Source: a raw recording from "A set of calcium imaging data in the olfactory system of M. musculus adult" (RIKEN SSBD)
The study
In vivo two-photon calcium imaging (Olympus FV1000) at several levels of the adult mouse olfactory system, comparing activity during nasal airflow (natural breathing, artificial sniffing or continuous flow) and during odors at several dilutions.

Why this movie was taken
It is one of a series of short scans of the dorsal olfactory bulb in an anesthetized mouse, showing mitral/tufted cell dendrites in glomeruli with GCaMP3 (brighter when calcium rises). No odor is listed and sniff times are unknown. Its exact role in the figure, and the meaning of "TimeController" in the file name, are unsure. Both panels show the same 509 x 509 µm field, 1.99 µm per pixel. Left (gray): fluorescence, fixed contrast, lightly smoothed. Right: dF/F after a 5 µm blur; black no change, red +12%, yellow +32%, white +60% or more, blue -10%, cyan -20%. There are only 3 frames, 0.429 s apart (0.0 to 0.9 s). The dF/F baseline is the mean of the whole movie, not a rest period, so each frame is part of its own reference. No motion or bleaching correction; detector offset not subtracted. The scan is too slow to resolve sniffs, and fast flicker or banding may be aliasing.

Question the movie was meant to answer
Without a listed odor, does fluorescence in the mitral/tufted cell dendrites change between frames, and if so, where and in which direction?

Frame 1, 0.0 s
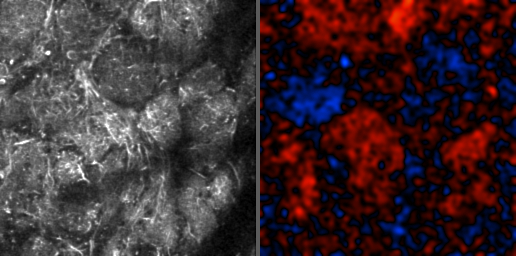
The dendrites of mitral and tufted cells, the output neurons of the olfactory bulb, fill these glomeruli on the bulb's dorsal surface. Each glomerulus gathers axons from sensory neurons that, as known from other work, mostly express one receptor type. Those axons release glutamate onto the dendritic tufts, while local interneurons shape and inhibit the response. Airflow alone can drive this input, at least partly because sensory neurons respond to mechanical force, so breathing can modulate activity without added odor (PMC7378796). The scan asks whether neighbouring glomeruli change calcium together or separately.

GCaMP3 reveals rounded, dendrite-packed glomeruli, fibre bundles running between them, and one large dim glomerulus in the upper centre, which probably holds few labelled dendrites or has low resting calcium. Calcium already appears slightly uneven across the bulb. Dendrites in the broad territory below the dim glomerulus, along the upper edge, at the lower left and in part of the right-hand cluster average roughly 4–11% above their movie mean, whereas territories to either side of the dim glomerulus average 3–5% below theirs. The dim glomerulus and the brightly labelled round one touching it sit near their means. These patches approach glomerular size, favouring local signals over pixel noise. Because the mean includes later frames, "above" could mean activity about to fall, and "below" activity about to rise; neither is yet excitation or inhibition.

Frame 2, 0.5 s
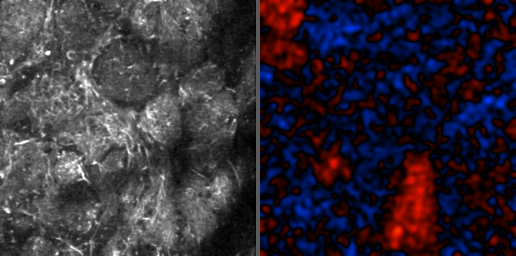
Calcium falls modestly in most mitral/tufted dendrites while a few compact territories rise, so the bulb's glomeruli are not changing as one. Dendrites below the large dim glomerulus fall from about 5% above their movie mean to about 1% below it, and those along most of the upper edge, at the lower left and in the right-hand cluster also drop. Meanwhile, a wedge-shaped, fibre-rich territory near the lower edge climbs from near its mean to about 9% above it, and a compact bright glomerulus to its left and the upper-left corner gain about 5%. The low territory left of the dim glomerulus recovers to its mean. The dim glomerulus and its bright round neighbour barely change.

The wedge rises while tissue beside it at the same height stays flat, which argues for a local change there and against uniform bleaching. The dendrites do not shift sideways, although a slight focus change could still contribute. Across the whole field the comparison is weaker: the image is probably built line by line over most of the frame interval, so upper and lower glomeruli are caught at different moments of any breathing rhythm. Anesthetized rodents breathe at 2–4 Hz (PMC7378796), about one breath per frame. Glomeruli may therefore receive differently timed airflow-driven or spontaneous input. The falls could be GCaMP3 decay after earlier activity or interneuron inhibition; these frames cannot separate them.

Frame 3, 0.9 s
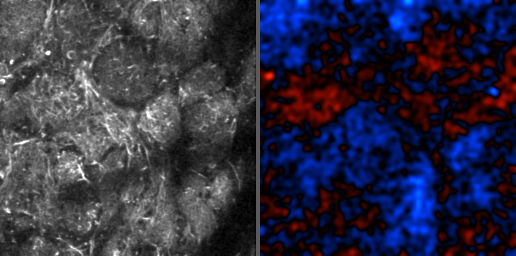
The calcium rise in the wedge-shaped territory near the lower edge has ended. Its dendrites swing from about 9% above their mean to about 9% below it within one frame, while their fibres stay in place. The upper-left corner also reverses, to about 7% below its mean, and the compact glomerulus drops to about 4% below. This could be a short burst of input ending, with calcium being cleared and GCaMP3 releasing it; GCaMP3 signals decay in about 0.2 s in beating heart cells (PMC4630588), so one frame interval is long enough. However, the wedge also ends about 9% below its level at 0.0 s. A burst that simply returned to its starting level would not do that, so the first frame may have caught an already raised level, or inhibition, a breathing rhythm or a focus change may have lowered the signal further.

Meanwhile, dendrites left of the large dim glomerulus continue their climb to about 5% above their mean, and territory to its right rises to about 3% above. Dendrites below it keep falling, to about 4% below. The dim glomerulus and its bright round neighbour again stay near their means.

The rises lie at similar heights between falling territory above and below, a rough horizontal band. That fits a shared rhythm sampled at different moments by the slow scan: faster odor-free scans in this series fluctuate by several percent at about 2.7–2.9 Hz, within the breathing range, with different phases in different patches. The wedge's sharp right side still favours a local difference, probably airflow-driven or spontaneous; without sniff times, its cause stays open.

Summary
Glomeruli in the olfactory bulb receive sensory axons that, as known from other work, mostly share one receptor type. Mitral and tufted dendrites receive this input and carry the bulb's output, while interneurons inhibit and shape it. Here GCaMP3 fluorescence varies modestly by territory.

At 0.0 s, dendrites below the large dim glomerulus, along the upper edge, at the lower left and in part of the right-hand cluster average about 4–11% above their movie mean. Territories flanking the dim glomerulus are about 3–5% below theirs. By 0.5 s, the first group has fallen to near or slightly below its mean, while a wedge-shaped, fibre-rich territory near the lower edge rises to about 9% above its mean and a compact glomerulus beside it and the upper-left corner gain about 5%. By 0.9 s, the wedge drops to about 9% below its mean, also about 9% below its level at 0.0 s, the upper-left corner reverses, and the flanking territories end 3–5% above their means. Across the field, fluorescence falls about 4% overall, but the dim glomerulus and its bright round neighbour hold steady. Local input, shared breathing or small focus changes could each contribute; the dendrites do not move sideways.

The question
Partly answered. Fluorescence changes between frames in both directions and in glomerulus-sized patches. The wedge rises at 0.5 s and falls at 0.9 s, the clearest local event. Dendrites below the dim glomerulus fall from 0.0 to 0.9 s, while territory to its left rises throughout. The upper edge falls after 0.0 s except at its left corner, which peaks at 0.5 s.

The movie shows where and in which direction signals change, but not why. Part of the pattern forms horizontal bands, as it does in another slow scan of this series, so a rhythm caught at different moments along the scan probably contributes. Faster odor-free scans in the series fluctuate at about 2.7–2.9 Hz, within the 2–4 Hz breathing range of anesthetized rodents (PMC7378796). With three frames, no rest baseline and no sniff times, this movie cannot show whether calcium rose above rest, separate decay from inhibition, or exclude a focus shift.

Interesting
1. The wedge brightens in only one frame while tissue to its right at the same height stays flat, then ends below where it started. One glomerulus, or a dendrite bundle serving it, may have received a brief burst of input, or may follow breathing at its own phase. Confidence is moderate that the change is local and low that it is neural. Faster scans with recorded breathing and a calcium-insensitive red marker would test this.

2. The large dim glomerulus stays close to its mean while several neighbours change. It may receive little airflow-driven input. Too little GCaMP3 is a weaker explanation, because similarly dim or dimmer territories did change, and the bright round glomerulus beside it was also steady. Confidence is moderate in the observation and low in the cause. An odor panel and a structural label would separate them.

3. Territory left of the dim glomerulus climbs as dendrites below it decline. They may respond at different breathing phases, be scanned at different moments of one shared rhythm, or be coupled in opposition by interneurons. The shared mean baseline exaggerates such contrasts, so confidence is low. Many faster, sniff-aligned repeats would test phase; controlled airflow would test its role; and local GABA-receptor block would test inhibition.

